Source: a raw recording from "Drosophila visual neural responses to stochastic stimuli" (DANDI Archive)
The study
The authors altered ion channel expression in single cell types of the fly motion-detection circuit and imaged neurons by two-photon microscopy during visual stimulation, to ask how input timing relates to the speed tuning of motion detection. T4 (light edges) and T5 (dark edges) are direction-selective.

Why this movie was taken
It is one recording of many, not chosen for what it shows. By its label (T4T5_GC6f_Mi1) it is a genetic control: Mi1 driver, no manipulation. Optic lobe of a living female fly; T4 and T5 express GCaMP6f, brighter when calcium rises. Left: fluorescence, fixed contrast. Right: dF/F against each pixel's 25th percentile in this clip, -100% (black) to +978.6% (white). First 780 of 12762 raw frames, 4 averaged per frame (about 0.31 s), 0 to 59.69 s; the 13 Hz rate is assumed, as the series header says 3 Hz. Stimulus content and times are not stored; scale not recorded. Stored frames appear already motion-corrected; 304 raw frames shifted over 8 px were moved back, lost parts left black, so margins, edges and jumps can be artefacts, also in dF/F. Stripes or uniform flicker are probably stray stimulus light. Bleaching is uncorrected. No structures are labelled.

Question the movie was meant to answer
In this control fly, does T4/T5 calcium fluorescence change during the session, and if so where and when?

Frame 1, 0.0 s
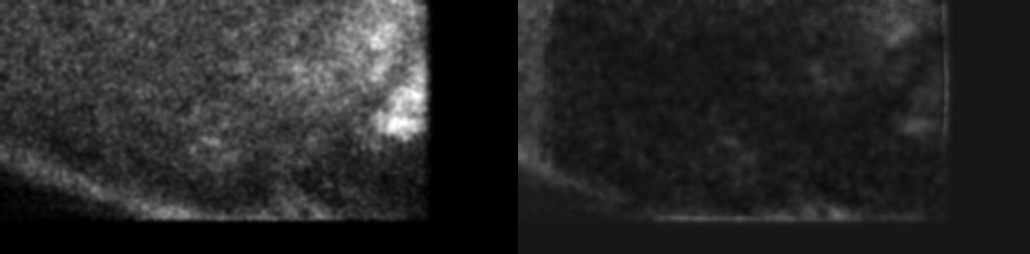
T4 and T5 neurons carry the fly's first strongly direction-selective signals. T4 dendrites in the medulla compare inputs arriving at different times from neighbouring points in visual space, including excitation from Mi1, when light edges move. T5 does the same for dark edges in the lobula. Both send axons to four lobula plate layers, each tuned to one direction, so in other recordings calcium rises in the terminals whose preferred motion is shown. This fly carries the Mi1 driver with no channel manipulation, so its T4/T5 calcium should reflect normal input timing, the baseline for asking how altered Mi1 would shift speed tuning.

At the start, GCaMP6f fluorescence is concentrated in clumped, neuropil-like patches at the edge of the scanned field, probably packed T4/T5 processes, possibly lobula plate terminals. The rest of the tissue is dim and grainy, and a thin band beside the dark background may be another layer of T4/T5 processes or simply the border of the tissue. Brightness alone mixes expression, depth and calcium. In dF/F most tissue lies near its own baseline and the bright patches only modestly above it, so no strong response is evident, though slight displacement could produce that excess. The sharper rises along the margins are probably registration artefacts, not calcium.

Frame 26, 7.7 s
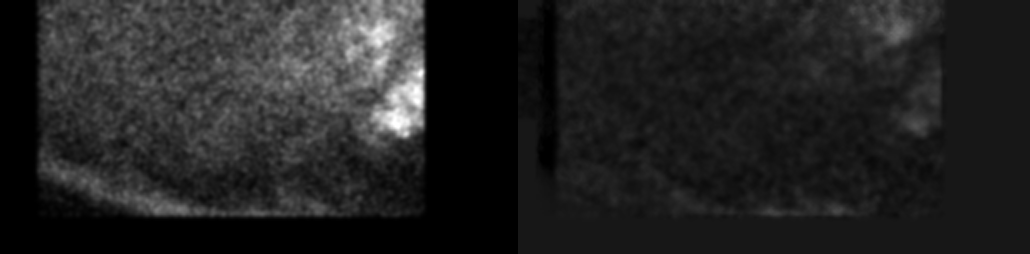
The T4/T5 neurons show no clear calcium response over these first seconds. The two bright patches keep their shape and stay modestly above their own baseline, with changes no larger than the flicker from moment to moment, and no neighbouring region joins them. GCaMP6f generally decays within about a second, so a single brief response would have faded. A persistent excess instead suggests steady activity, a slightly different tissue position from the rest of the clip, or brighter fluorescence before bleaching. These cannot be separated yet, and short transients could fall between the moments sampled.

T4/T5 axons respond strongly in other recordings when motion in their preferred direction crosses their receptive fields, so this quiet may mean no effective stimulus was present, but the stimulus is unknown. The dim tissue also holds near baseline. Its apparent loss at the far margin is a registration shift, not falling calcium.

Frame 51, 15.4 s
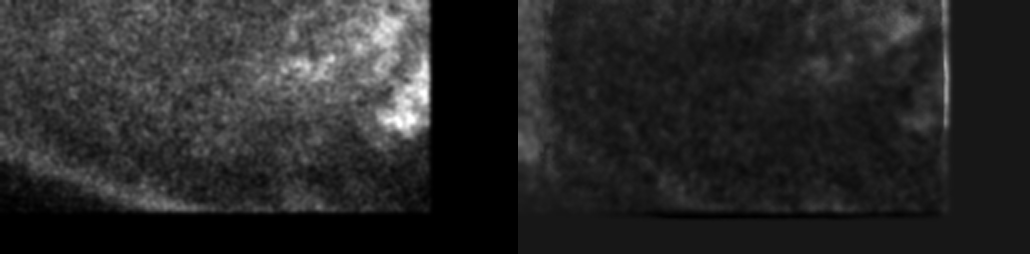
The T4/T5 neurons give a strong calcium response that sweeps across the tissue, as retinotopic neurons do when a moving edge crosses their receptive fields in turn. Fine streaks between the bright patches and the thin band appear first, at 11.1 s. By 11.7 s a cluster beside the patches and another in the central tissue are severalfold above baseline. The central activity then travels away from the patches and reaches the upper margin at 12.9 to 13.5 s, while a brightening runs the same way along the thin band within about a second and nearly triples its signal. The cluster beside the patches lasts longer, bright until 13.8 s and faint by 15.4 s, which suggests prolonged input as well as GCaMP6f decay.

The patches keep their outline and their distance from the edge of the scan, so the blank margins are alignment errors rather than brain movement, and a focus shift is unlikely. Five other flies of the study, two of them Mi1 controls, also brighten near 12 s, and stray stimulus light rises from about 8 to 13 s, faintly here and clearly in several of them. A light edge exciting T4 is therefore the likeliest cause, though the stimulus is not stored.

The band evidently contains T4/T5 processes, possibly T4 dendrites in the innermost medulla layer. A strand joining it to the central cluster at 12.0 s is probably a bundle of their neurites.

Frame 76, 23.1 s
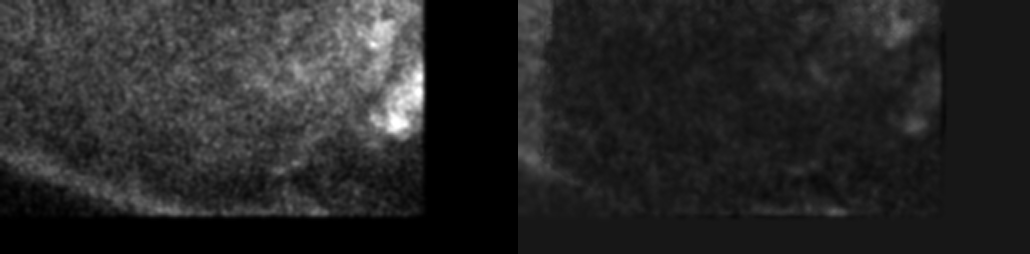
The T4/T5 neurons return to a quiet state, with no new response on the scale of the sweep near 12 s. The central and far dim tissue and the thin band stay near their own baselines, as expected if the calcium that entered during the response has been cleared and no moving edge followed.

The cluster beside the bright patches is the exception. It stays roughly 10 to 20% above its level before the sweep, wavers without a clear peak, and is weakest at 23.1 s. GCaMP6f decay alone cannot hold a signal for this long. The neighbouring patches keep their position and outline, so a slightly different focal plane is the less likely explanation and weak ongoing input the more likely one. Stray stimulus light also stays a little higher than in the first 8 s, so steady illumination may be part of that input, or may add slightly to the measured signal.

The bright patches keep their steady modest excess, probably expression and resting calcium plus position. The thin band's remaining excess lies mostly near shifting margins and is not a response.

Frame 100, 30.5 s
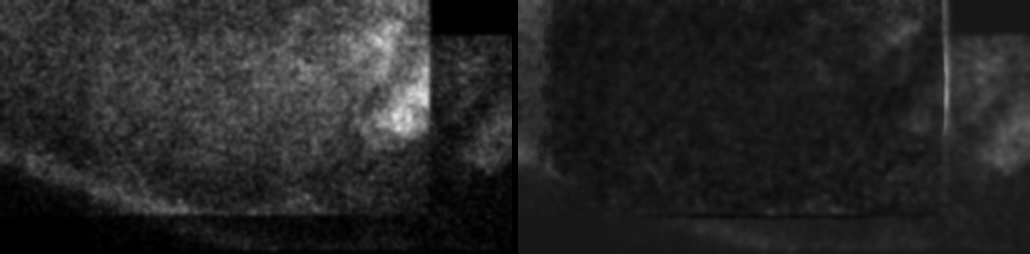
The T4/T5 neurons respond again with a weaker sweep in the same direction as at 12 s, then fall quiet. An elongated cluster lights up in the tissue near the thin band at 23.4 s and spreads at 23.7 s, when the nearest stretch of the band also brightens. The activity passes through the central tissue at 24.0 to 24.3 s and reaches the upper margin at 25.2 to 25.5 s; it is nearly gone by 26.8 s. Each site rises and falls within about a second, so calcium is entering neighbouring retinotopic columns in turn and being cleared at normal GCaMP6f speed.

Stray stimulus light falls at about this time, here faintly and more clearly in other flies of the study, several of which also brighten between 24 and 25 s. A dark edge exciting T5 would fit this. The band responds much less than at 12 s, consistent with it belonging mainly to T4, but both assignments are guesses. The bright patches hold their place, so displacement does not explain the sequence.

The tissue then stays at baseline. The patches' dimming at 30.5 s, and the faint tissue appearing beyond them, come from averaging displaced raw frames, not from a calcium change.

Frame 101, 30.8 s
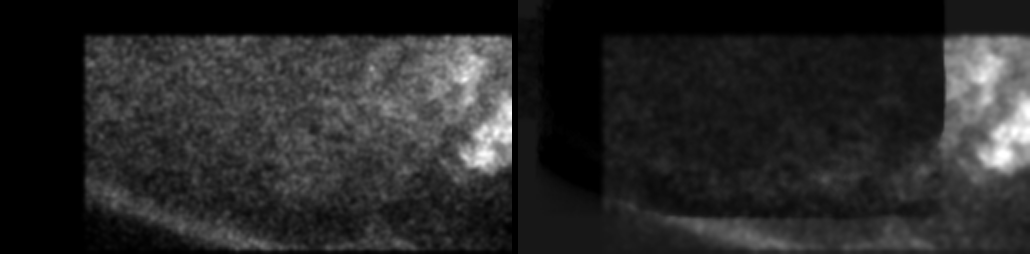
The T4/T5 neurons show no identifiable calcium response here; their image is displaced as a block. The two bright patches keep their shape and spacing and shift together with the thin band and dim tissue, whereas active terminals would brighten in place and in limited retinotopic groups. The very large dF/F over the patches arises because they now cover pixels whose baseline was almost empty.

The brain itself has not moved. The patches lie at the same distance from the edge of the scanned field before and after the jump, so the tissue stayed where it was under the microscope and only the stored alignment changed. The faint tissue at 30.5 s was the first part of this jump. The patches' apparent recovery in brightness needs no calcium influx, and from here their dF/F cannot be read as activity.

The tissue away from the patches remains dim and even, so there is no sign that a response accompanied the jump.

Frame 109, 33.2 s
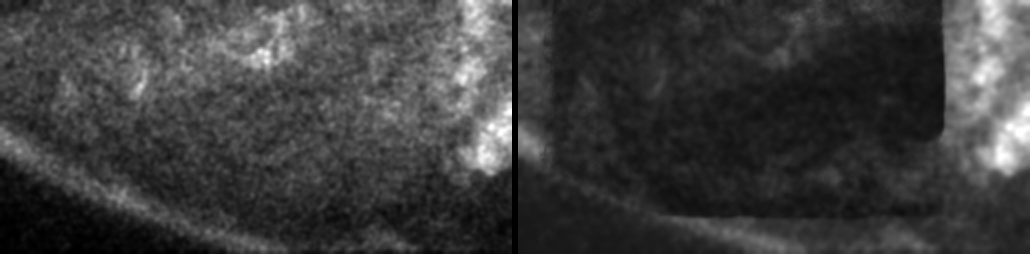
A new wave of T4/T5 calcium begins, this time at the end of the tissue where the earlier sweeps finished. At 31.7 s the tissue is uniform and near baseline. By 32.9 s a compact cluster has appeared at the upper margin, with fainter clumps farther from the bright patches, and by 33.2 s the cluster lies deeper in the tissue and the far end of the thin band has begun to brighten. Successive activation of neighbouring retinotopic columns explains this, since the centre of activity moves while the patches keep their position and outline.

Five other flies of the study also brighten at about 33 s after their recordings begin, as they did near 12 s. A response shared at the same moment by different animals points to the visual stimulus rather than to this fly's own movement. Stray light is rising again, so another light edge is likely, now crossing the receptive fields from the opposite side.

The bright patches' large dF/F still reflects their near-empty baseline, not a response.

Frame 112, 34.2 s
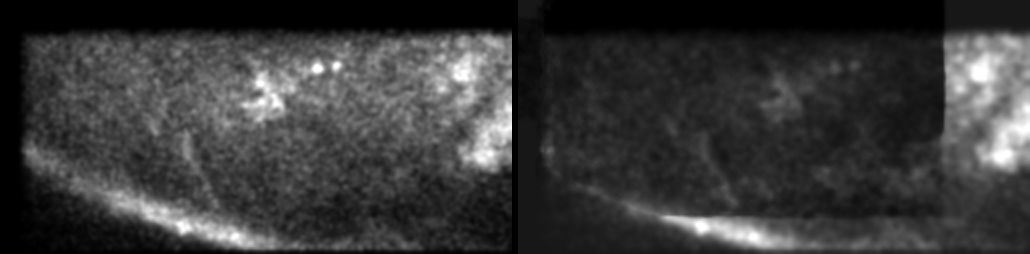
The T4/T5 calcium wave travels on through the tissue toward the bright patches. In the thin band its far end peaks at 33.8 s and its middle at 34.2 s, at about two and a half times baseline, and the deeper cluster advances with it: a clump at 33.5 s, a compact forked shape at 33.8 s, and a wider branched one at 34.2 s. The outline changes every 0.3 s because calcium is falling in one set of processes as it rises in the next, as expected of retinotopic neurons behind a moving edge.

A passage through the focal plane is a poor explanation. The patches keep their position and overall outline, the upper one gaining only about 10%, and the brightening runs along the band in order rather than appearing all at once. Five other flies of the study brighten at the same time.

A fine strand now runs from the band toward the cluster, in the place where a strand lit up at 12.0 s. It is probably a bundle of T4/T5 neurites linking the two sites, perhaps T4 fibres on their way to the lobula plate. The two round spots beside the cluster may be processes cut in cross-section. The blank margins are registration losses.

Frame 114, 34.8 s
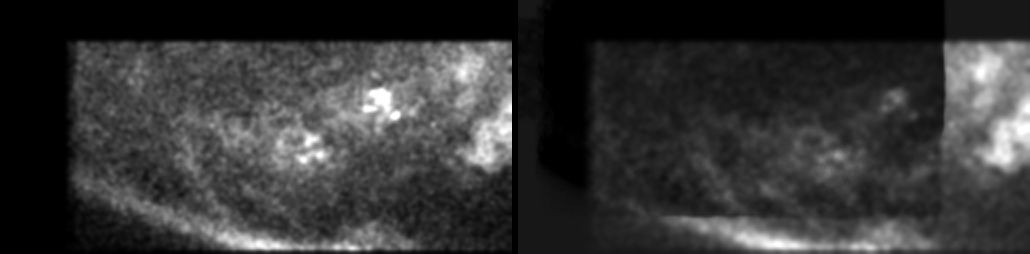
The T4/T5 calcium wave reaches the central tissue and then the neighbourhood of the bright patches. The central region peaks at 34.5 s at about twice its quiet level, when a broad clump replaces the branched cluster, and by 34.8 s a compact cluster nearer the patches has become bright. The brightest stretch of the thin band moves the same way and passes its nearer end at 34.5 s. At 12 s the same band was crossed in the opposite order, so the motion that drives these cells has probably reversed direction.

The ring-like group at 34.8 s could be looping neurites or a soma with a dim nucleus; its identity is a guess. The strand brightens and fades together with the tissue at its ends, as a neurite carrying the response would.

The blank margins grow while the patches barely move. Similar margins earlier in the recording left the edge of the scan and the tissue in place, so this is probably the alignment being misled by the bright moving activity, not brain movement. dF/F understates the cluster beside the patches, because the patches' own brightness raised the baseline at that position before the image jumped.

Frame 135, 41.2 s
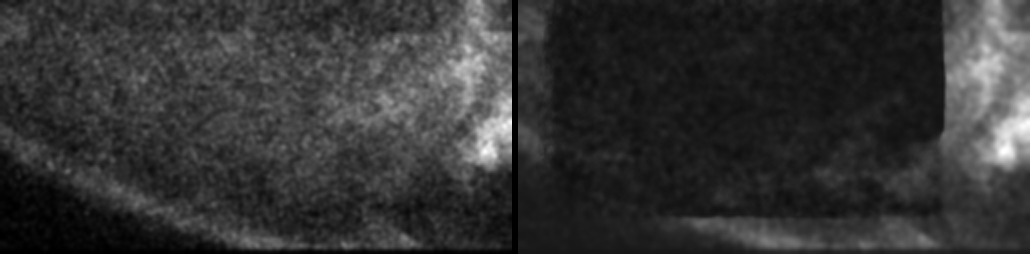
The T4/T5 wave leaves the field beside the bright patches, and one group of processes there stays active for several seconds. The cluster near the patches peaks at 35.1 s at about twice its quiet level, and a streaked structure next to the thin band peaks last, at 35.7 s. Similar streaks in the same place came first at 11.1 s, so the whole sequence has run backwards, as it should if the direction of motion reversed. The band dims as the wave passes.

The cluster does not return to rest with its surroundings. It holds well above baseline, peaks again at 37.8 s, and declines to near rest by 41.2 s. The patches, band and central tissue hold nearly steady meanwhile, so focus change is unlikely, and GCaMP6f decay alone is too fast; prolonged or renewed calcium entry is more likely. The same cluster also outlasted the sweep near 12 s. Its dF/F barely rises because the patches' brightness raised the baseline at that position before the image jumped.

The lost margins return at 41.2 s without the patches moving, which is a change of alignment. The patches' high dF/F remains a baseline effect.

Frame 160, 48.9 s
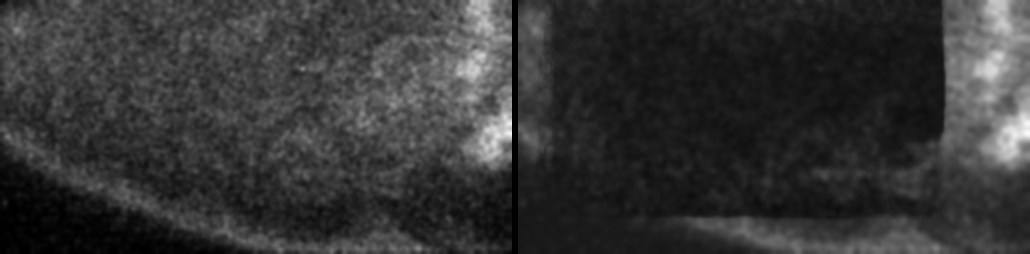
A weak T4/T5 calcium wave crosses the tissue toward the bright patches, in the same direction as the one at 34 s. The tissue is quiet through 43.7 s apart from slight wavering beside the patches. At 44.9 s an elongated cluster lights up at the upper margin, peaking at about 1.6 times its quiet level at 45.5 s. The central tissue follows at 46.5 to 46.8 s, at about 1.5 times, and the region beside the patches at 47.1 s, faintly. By 48.0 s most of it has faded. The orderly progression, with the patches in place, fits retinotopic columns responding in turn and does not need processes carried in from outside the field.

The thin band brightens only slightly, as at 24 s. Both weak waves came while stray stimulus light was falling, so they probably reflect dark edges and T5, whereas the strong waves near 12 and 34 s came with rising light and probably T4. Other flies of the study also brighten between about 46 and 48 s.

The blank margins at 46.5 s are alignment errors. The patches' fluorescence declines by about a tenth over this interval, perhaps through bleaching or slow drift, while their high dF/F is still a baseline effect.

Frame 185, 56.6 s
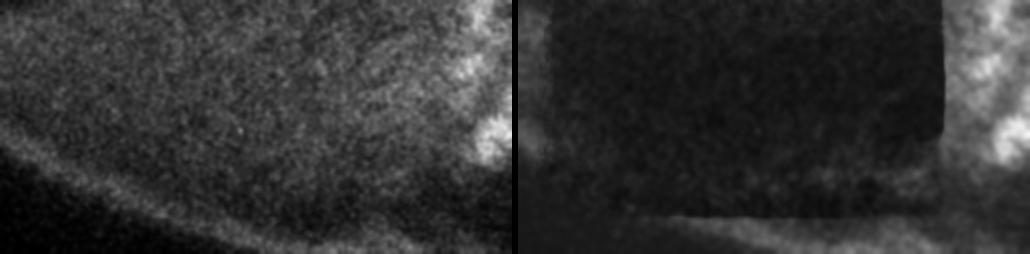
The T4/T5 neurons stay quiet throughout, with no calcium response distinguishable from noise. The central tissue, the thin band and the region near the bright patches all hold near their resting levels. The patches change slightly in texture, and the lower one looks rounder at 50.2 and 56.6 s, but these differences are no larger than the flicker between moments. They probably reflect few photons and slight movement.

Stray stimulus light is at its lower level here, steady as it was in the first 8 s and from 27 to 32 s, when the tissue was quiet too, and other flies of the study are also mostly quiet over this stretch. The silence therefore probably means that no edge was moving. T4/T5 respond to motion rather than to steady darkness, so this is how healthy direction-selective neurons should behave between stimuli.

The patches still show a large dF/F excess although their fluorescence is now about a sixth lower than in the first half minute. The excess cannot be a response: their present position held little tissue signal for much of the clip, which keeps the baseline low.

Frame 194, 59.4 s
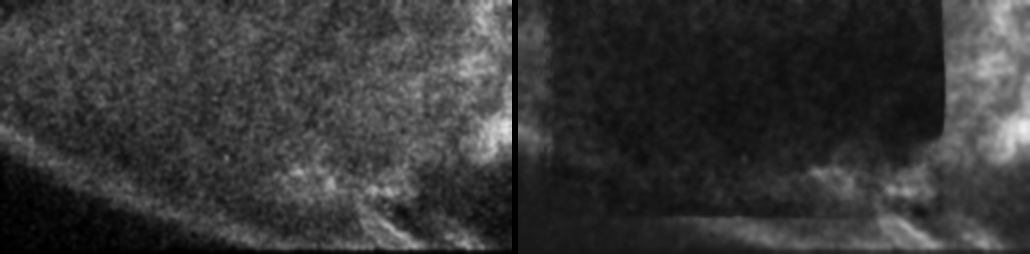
A new T4/T5 response begins as the clip nears its end, starting on the side of the bright patches as it did at 11 s. The tissue stays quiet until 58.5 s, when faint streaks show near the thin band. At 59.1 s a compact bar appears above them, joined to the band by a strand, and the streaks brighten to nearly twice their resting level; by 59.4 s the bar has broken into clumps, a second group has appeared farther from the patches, and the streaks are broader. Activity spreading from one set of retinotopic processes to the next redraws the outline in this way.

Stray stimulus light begins to rise again after about 57 s, faintly here and more clearly in other flies of the study, so a light edge moving in the same direction as near 12 s is the likely cause. The streaks and the strand lie where similar ones lit up at 11.1 s and 35.7 s, which makes them neurites that take part in each strong response rather than tracheae drifting into focus.

The patches dim slightly at 59.4 s without changing place, so a small movement may be mixed in. The streaks' dF/F is inflated by a near-empty baseline, but their fluorescence also doubles against their own quiet level.

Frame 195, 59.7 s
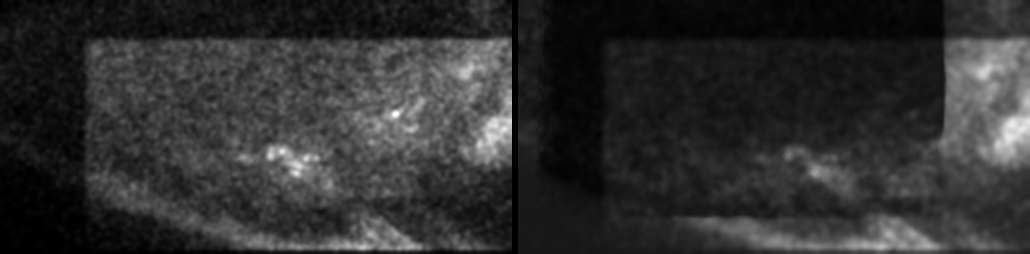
The T4/T5 response is advancing away from the streaks when the clip ends. Between 59.4 and 59.7 s the main cluster shifts farther from the streaks and toward the central tissue, a bright spot with a diffuse surround appears nearer the patches, and the nearest stretch of the thin band begins to brighten. The streaks are already fading. The patches stay in place and keep their outline, so different processes are being recruited in turn, not carried into view. The blank margins return because of registration.

This is the order seen at 11 to 12 s, with streaks first and then the central and near-patch clusters, and the reverse of 33 to 36 s, when the streaks came last. The edge driving it is probably moving in the direction it took near 12 s. The response is cut off before it can reach the upper margin.

T4/T5 fluorescence therefore does change in this control, briefly and in ordered sweeps. Five other flies of the study respond at matching times, so calcium responses to the visual stimulus are the best explanation, although the stimulus record is missing and the direction and contrast of each edge are inferred.

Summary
T4 and T5 dendrites compare inputs arriving at different times from neighbouring points in space, Mi1 being one of T4's excitatory inputs, and their axons carry direction-selective signals to the lobula plate. Motion in the preferred direction normally raises calcium, which GCaMP6f reports.

Here the T4/T5 tissue was mostly quiet between brief sweeps of activity. A strong sweep at 11 to 14 s ran away from the bright patches, along the thin band and through the deeper tissue to the upper margin. A weaker one at 23.4 to 26 s took the same direction. At 33 to 36 s a strong sweep ran the opposite way, and at 44.9 to 47.4 s a weak one followed it. A fifth was starting away from the patches at 58.5 to 59.7 s. Around 30.5 s the tissue image jumped to a new position through a change of alignment, with the tissue fixed in the scanned field, so the patches' large later dF/F is a baseline effect.

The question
Yes. T4/T5 fluorescence rises two- to threefold near 12 and 34 s and more weakly near 24 and 46 s, in the thin band and in the dim tissue between it and the patches, and rises again at the end. Several lines of evidence point to calcium evoked by the stimulus: neighbouring sites light up in order, the order reverses, the patches stay in place, and five other flies of the study, two of them Mi1 controls, show closely similar time courses with no lag beyond about 0.3 s. Stray stimulus light rises with the strong sweeps and falls with the weak ones, so light edges driving T4 and dark edges driving T5 are likely, but the stimulus is not stored and this is an inference. The frames at 34.2 and 59.7 s show sweeps in progress; those at 23.1 and 56.6 s show quiet tissue. Mi1-dependent timing is not tested.

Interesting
1. The streaks near the band came first at 11 s and last at 35.7 s, and the band was crossed in opposite orders. Edges moving in opposite directions would do this. I am confident that the responses follow the stimulus and moderately confident about the edges. The logged stimulus, or edges shown in four directions, would settle it.

2. The thin band brightened about two and a half to three times with rising light but much less with falling light, while deeper clusters joined both. T4 dendrites lie in the innermost medulla layer and T5 dendrites in the first lobula layer [PMC6797552], so the band may be T4 dendrites and the strand T4 neurites. Confidence is low to moderate. Imaging with drivers for T4 or T5 alone would test it.

3. The bright patches changed by about a tenth at most during the sweeps, while the cluster beside them stayed active for seconds after the strong ones, with a second peak at 37.8 s. The patches may be terminals whose preferred direction was not shown, or structures with high expression that do not respond. Confidence is low. Anatomical markers for lobula plate layers, with edges moving in four directions, would identify them.

